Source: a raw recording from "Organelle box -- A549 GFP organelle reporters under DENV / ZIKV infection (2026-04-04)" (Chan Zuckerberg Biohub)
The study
Live human A549 lung adenocarcinoma cells, each well carrying one GFP-tagged organelle marker, were imaged in 3D every 6 h on a spinning-disk confocal, uninfected or infected with Dengue or Zika virus.

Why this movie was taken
It is one of 9 fields from the Zika well (A6) with GFP-tagged PNPLA2, a marker for lipid droplets; Dengue (A5) and uninfected (A4) wells were filmed for comparison. Left: GFP, maximum projection that may not span the whole cell depth, gamma 0.7, fixed contrast; the brightest parts can saturate. Right: label-free phase of the same field, one plane. 0.352 µm per pixel. Five frames, at 0, 6, 12, 18 and 24 h after the first; filming began a few hours after virus was added, exact delay and dose not given. No channel shows which cells are infected. Cells can move, divide or detach unseen between frames. Bleaching, drift and focus are uncorrected. Each condition is one well, and its fields may overlap, so they are not independent replicates. The field was not chosen for what it shows.

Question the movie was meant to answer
Do the level and distribution of PNPLA2-GFP, and the cells' appearance in phase, change over 24 h in a Zika-exposed well, and if so, in which cells and when?

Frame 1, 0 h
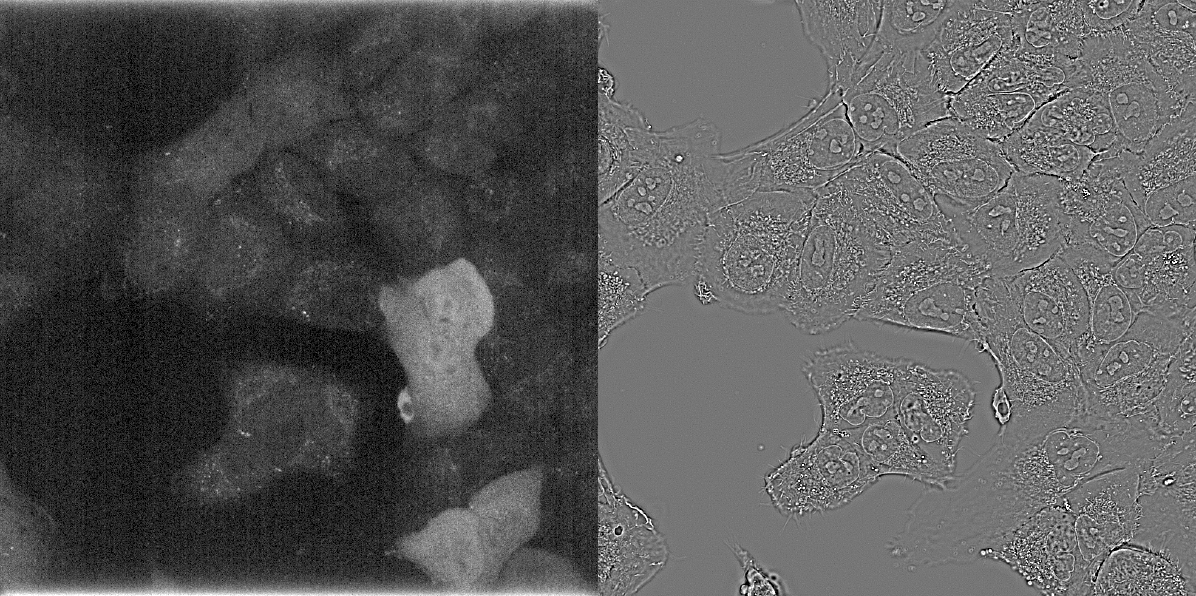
These A549 lung carcinoma cells store fatty acids as triglyceride in lipid droplets. PNPLA2 (adipose triglyceride lipase) starts releasing them, cutting triglyceride to diacylglycerol at the droplet surface, where other proteins switch it on or restrain it. The freed fatty acids feed mitochondrial oxidation and membrane synthesis. Flaviviruses replicate on remodelled ER, the membrane from which droplets form. In other work their capsid binds droplets, and Dengue promotes droplet breakdown by lipophagy; effects of Zika on droplets vary with cell type, and in neural cells it lowers PNPLA2 while droplets accumulate (PMC9992922). The experiment asks whether PNPLA2 changes level or place as infection proceeds.

At this first time point most cells look healthy: they are well spread, in a sheet with open edges and a small separate island, with clear nuclei, nucleoli and granular cytoplasm. Two compact refractile bodies at the margins of the view could be rounded cells or fragments, so the field is not wholly free of damage. PNPLA2-GFP is already uneven. Most cells are dim with scattered puncta, plausibly droplet-associated enzyme, although phase granules alone cannot be called droplets. A few cells at the sheet's edge and below it are much brighter and almost uniformly filled, apparently across the nucleus too, suggesting a large soluble pool, perhaps from high expression or freed GFP. A small ring-shaped body beside one bright cell matches a compact, refractile structure in phase, possibly a retracted process or cell fragment. Since infected cells are unmarked and filming began after virus addition, this is not an uninfected baseline, and the brightness differences cannot be attributed to Zika.

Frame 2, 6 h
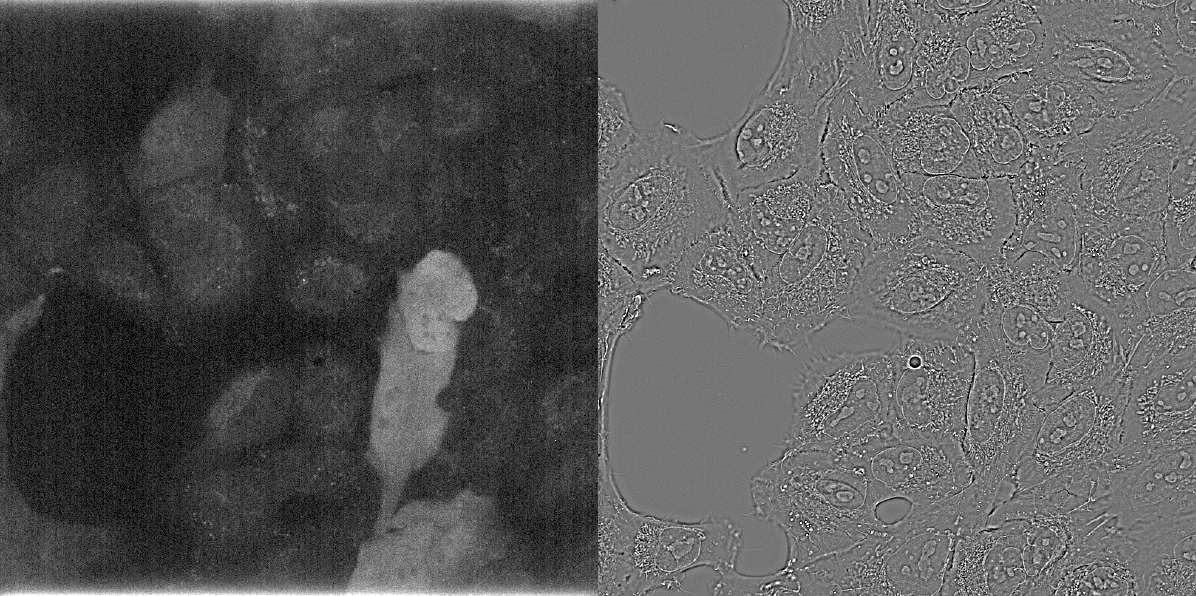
The sheet is closing its gaps: over 6 h the separate island has joined the neighbouring cells, leaving a small hole between them, while larger cell-free areas remain at the sheet's margins. Cell-free space has fallen from about 25% to 15% of the field. Crawling and spreading, perhaps with unseen divisions, probably account for this, as expected of A549 cells with free edges. Phase shows clear nuclei and nucleoli and no widespread rounding, so no obvious cytopathic effect has appeared.

The strongly PNPLA2-GFP-positive cells keep their diffuse signal while changing shape. One has stretched into a tapered form reaching the bright cells below, and a compact neighbour seems to overlap it. The sharply bounded brighter patch there probably sums two cells' signal in projection, so it need not mean more enzyme. The ring-shaped body is no longer evident.

Dim cells still carry scattered puncta, but bright ones are sparser, down by roughly a third per cell area, while the dim cells' mean signal barely changes. Less enzyme on droplets, droplet loss, focus or bleaching could each explain that. Fields from the uninfected well lose puncta over the same 6 h, so the drop needs no Zika effect.

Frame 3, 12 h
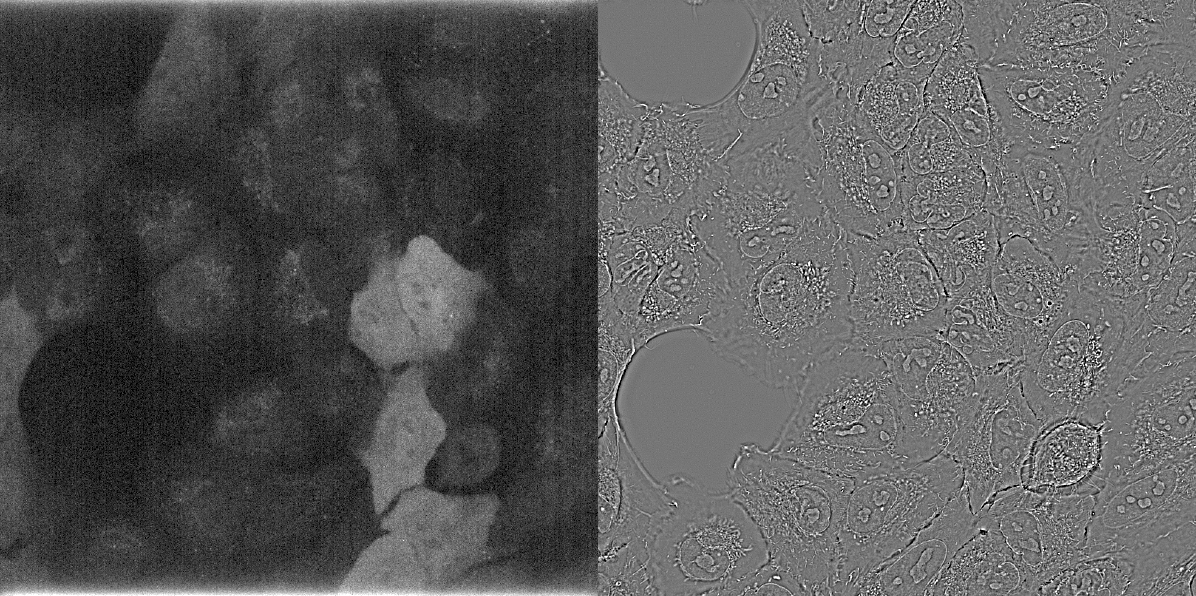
The A549 cells keep migrating and packing into a more continuous sheet. The small hole has closed and the larger cell-free areas have shrunk, so their motility and adhesion persist. One PNPLA2-GFP-dim cell has become compact and thick-edged in phase. Early mitotic rounding or stress-related retraction could explain it; a single such cell is not evidence of Zika cytopathic effect, and rounded cells occur in the uninfected well too.

The strongly PNPLA2-GFP-positive cells have rearranged. Two now abut along a narrow dark seam where the overlap was, with a third just below. This supports overlap as part of the earlier bright patch, though one cell remains slightly brighter. Phase appears to show three nuclei under these cells where two were visible 6 h earlier, so the apparent extra cell could come from a division or from one previously hidden. Their signal still fills the nucleus, leaving dark spots that are probably nucleoli, as expected of a soluble pool.

In dim cells, PNPLA2-GFP still forms weak granular clusters, partly beside nuclei, but discrete bright puncta have thinned further. The mean signal of these cells is almost unchanged, so this looks more like weaker or fewer concentrated spots than loss of enzyme. The uninfected fields show no further drop in this interval, but the counts are small and focus could contribute, so a Zika effect is not established.

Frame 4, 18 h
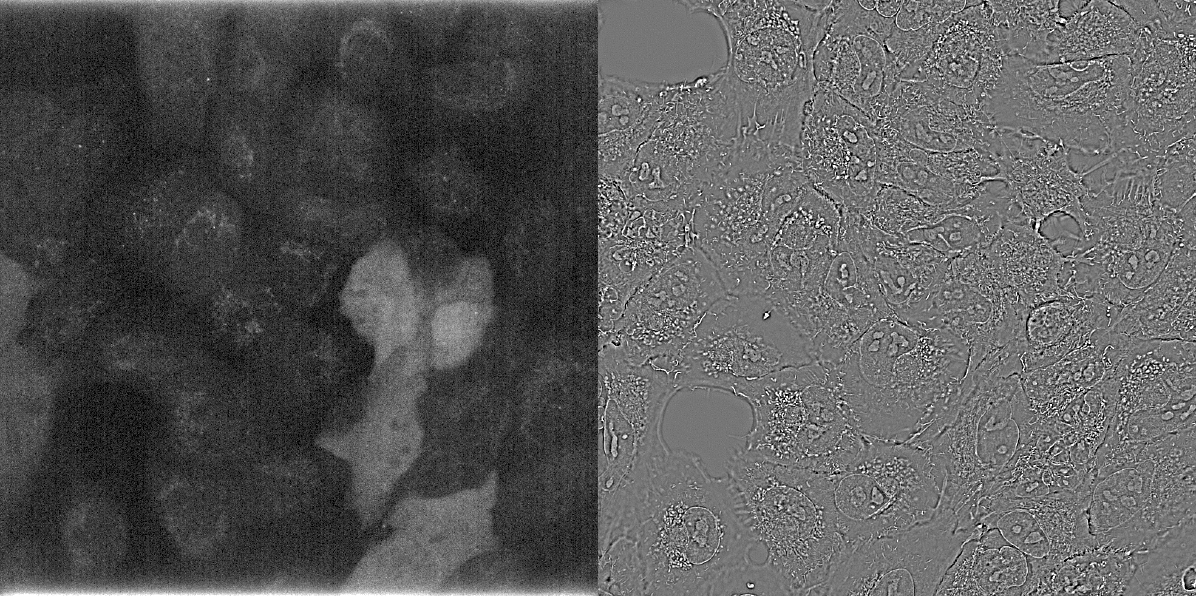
The A549 cells are still migrating and filling free space: both larger cell-free areas have shrunk, although a small new opening, probably an intercellular gap, appears elsewhere. Phase still shows mostly spread cells with intact-looking nuclei. The compact, PNPLA2-GFP-dim cell from 12 h is no longer evident at its site; it could have respread, divided, moved or detached.

The two strongly PNPLA2-GFP-positive cells have separated, while the one below has stretched up to meet the left cell and extended a side process. To the right, a compact bright body lies against a dimmer positive area and matches a rounded, thick-edged cell in phase. Greater thickness or overlap probably concentrates its diffuse signal in projection, without requiring more enzyme.

In several dim cells, PNPLA2-GFP forms clearer puncta and partial rims beside nuclei. In one cell the GFP crescent lies directly over a crescent of coarse phase-bright granules, which supports enzyme gathered on clustered droplets, though no lipid stain confirms it. Strong puncta have recovered from their 12 h low to about the 6 h density, so there is no progressive loss. The uninfected fields show no such rebound, but the difference is small, focus or cell turnover could contribute, and one well per condition cannot make it a Zika effect.

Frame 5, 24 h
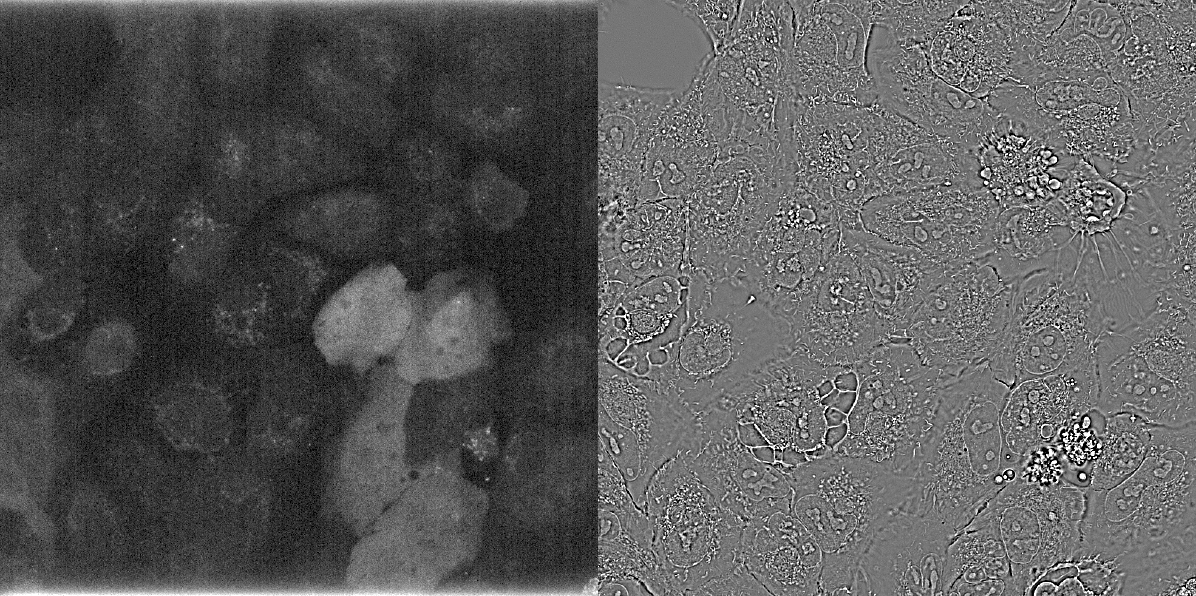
Several A549 cells become visibly damaged between 18 and 24 h, the first clear cytopathic-looking change here. Two neighbours are compact and coarsely blebbed or granular, one trailing retraction fibres, and two shrunken granular bodies lie beside the strongly positive cells; apoptosis or another form of death is plausible. At least three other cells, one cut by the edge of the view, have large clear compartments at their margins, either vacuoles or blebs. PNPLA2-GFP is weaker there than in the adjoining cell body, as expected of fluid-filled spaces. In other work Zika causes apoptosis and ER-derived vacuoles (PMC6971992). Similar compartments and damaged cells appear by 24 h in other Zika and Dengue fields but not in two uninfected fields, which favours infection over general culture stress, with one well per condition. Most cells stay spread, and the lower cell-free area has closed.

One shrunken body has dense PNPLA2-GFP granules; its partner lacks them, though it overlies the edge of a bright cell. Collapsed cytoplasm probably crowds the enzyme, perhaps with droplets, without requiring more of it. The fibre-trailing cell has diffuse signal. In one vacuolated cell, PNPLA2-GFP forms a partial ring over phase-bright granules around a rounded granular zone beside the nucleus, probably clustered droplets; the other fully visible one has only weak puncta around its cell body.

The strongly positive cells look intact: the upper two abut again, and the compact bright area is broader, with nucleolus-like dark spots, suggesting respreading or shifted overlap. Damage therefore does not track high PNPLA2-GFP, and no field-wide change accompanies it.

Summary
In these A549 cells, PNPLA2 acts at lipid droplet surfaces, releasing fatty acids for mitochondria and membrane synthesis. Zika replicates on the ER membrane from which droplets form, so infection could alter both. From 0 to 18 h the cells mainly crawled, spread and packed together: the island joined the sheet by 6 h, and cell-free space fell from about 25% to 4% of the field. One compact cell at 12 h was ambiguous between mitosis and stress.

PNPLA2-GFP was uneven throughout. Dim cells carried puncta that thinned at 6 and 12 h and partly recovered at 18 and 24 h. Some then formed crescents or a ring beside nuclei, over phase-bright granules that are probably clustered droplets. A few strongly positive cells kept a diffuse, apparently soluble pool while changing shape and contacts. By 24 h several cells were blebbed, granular or shrunken, and at least three had large clear marginal compartments. Most others, including the strongly positive ones, remained spread, so damage was scattered rather than sheet-wide.

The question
Partly. Phase appearance changes clearly, but late and in a minority: clearly damaged or vacuolated cells appear at 24 h and are not evident at 18 h. Similar damage is present by 24 h in two other Zika fields and one Dengue field, and absent from two uninfected fields, so infection is its likeliest cause. With one well per condition and infected cells unmarked, this is not proof.

PNPLA2-GFP shows no consistent field-wide rise or fall: dim cells' mean signal stays within about 10%. The early loss of puncta also occurs in uninfected fields. Distribution shifts modestly in some dim cells, toward granule clusters beside nuclei (18 and 24 h), and one shrunken body holds dense granules (24 h). Strongly positive cells stay diffuse in all frames. Bleaching, focus, cell turnover and the lack of a pre-infection frame prevent assigning any PNPLA2 change to Zika.

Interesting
1. The clear marginal compartments at 24 h might be ER-derived vacuoles, swollen endosomes, blebs or trapped extracellular fluid. They resemble compartments in other Zika and Dengue fields and are not seen in two uninfected fields. Their presence is certain, their identity is not. An ER marker, a fluid-phase dextran and Zika envelope staining, in replicate infected and uninfected wells, would separate these.

2. The two shrunken bodies at 24 h lie near where the compact cell sat at 12 h. They could be daughters dying after division, or one fragmented cell; a link is only a guess, since 18 h shows no continuity. Imaging every few minutes with a chromatin label and caspase reporter would test it.

3. The strongly positive cells appear to hold PNPLA2-GFP in the nucleus, with nucleolus-like dark spots. Bright cells of this kind occur in the uninfected well too, so they need no infection. Full-length fusion seems large for easy passive entry, so freed or truncated fusion, or active import, is possible; GFP fusions of the related PNPLA5 lacking the droplet-targeting end fill cytoplasm or nucleus in HeLa cells (PMC3669214). Confidence is moderate, because projection adds cytoplasm above and below. Single optical sections and a GFP immunoblot of sorted bright cells would help.

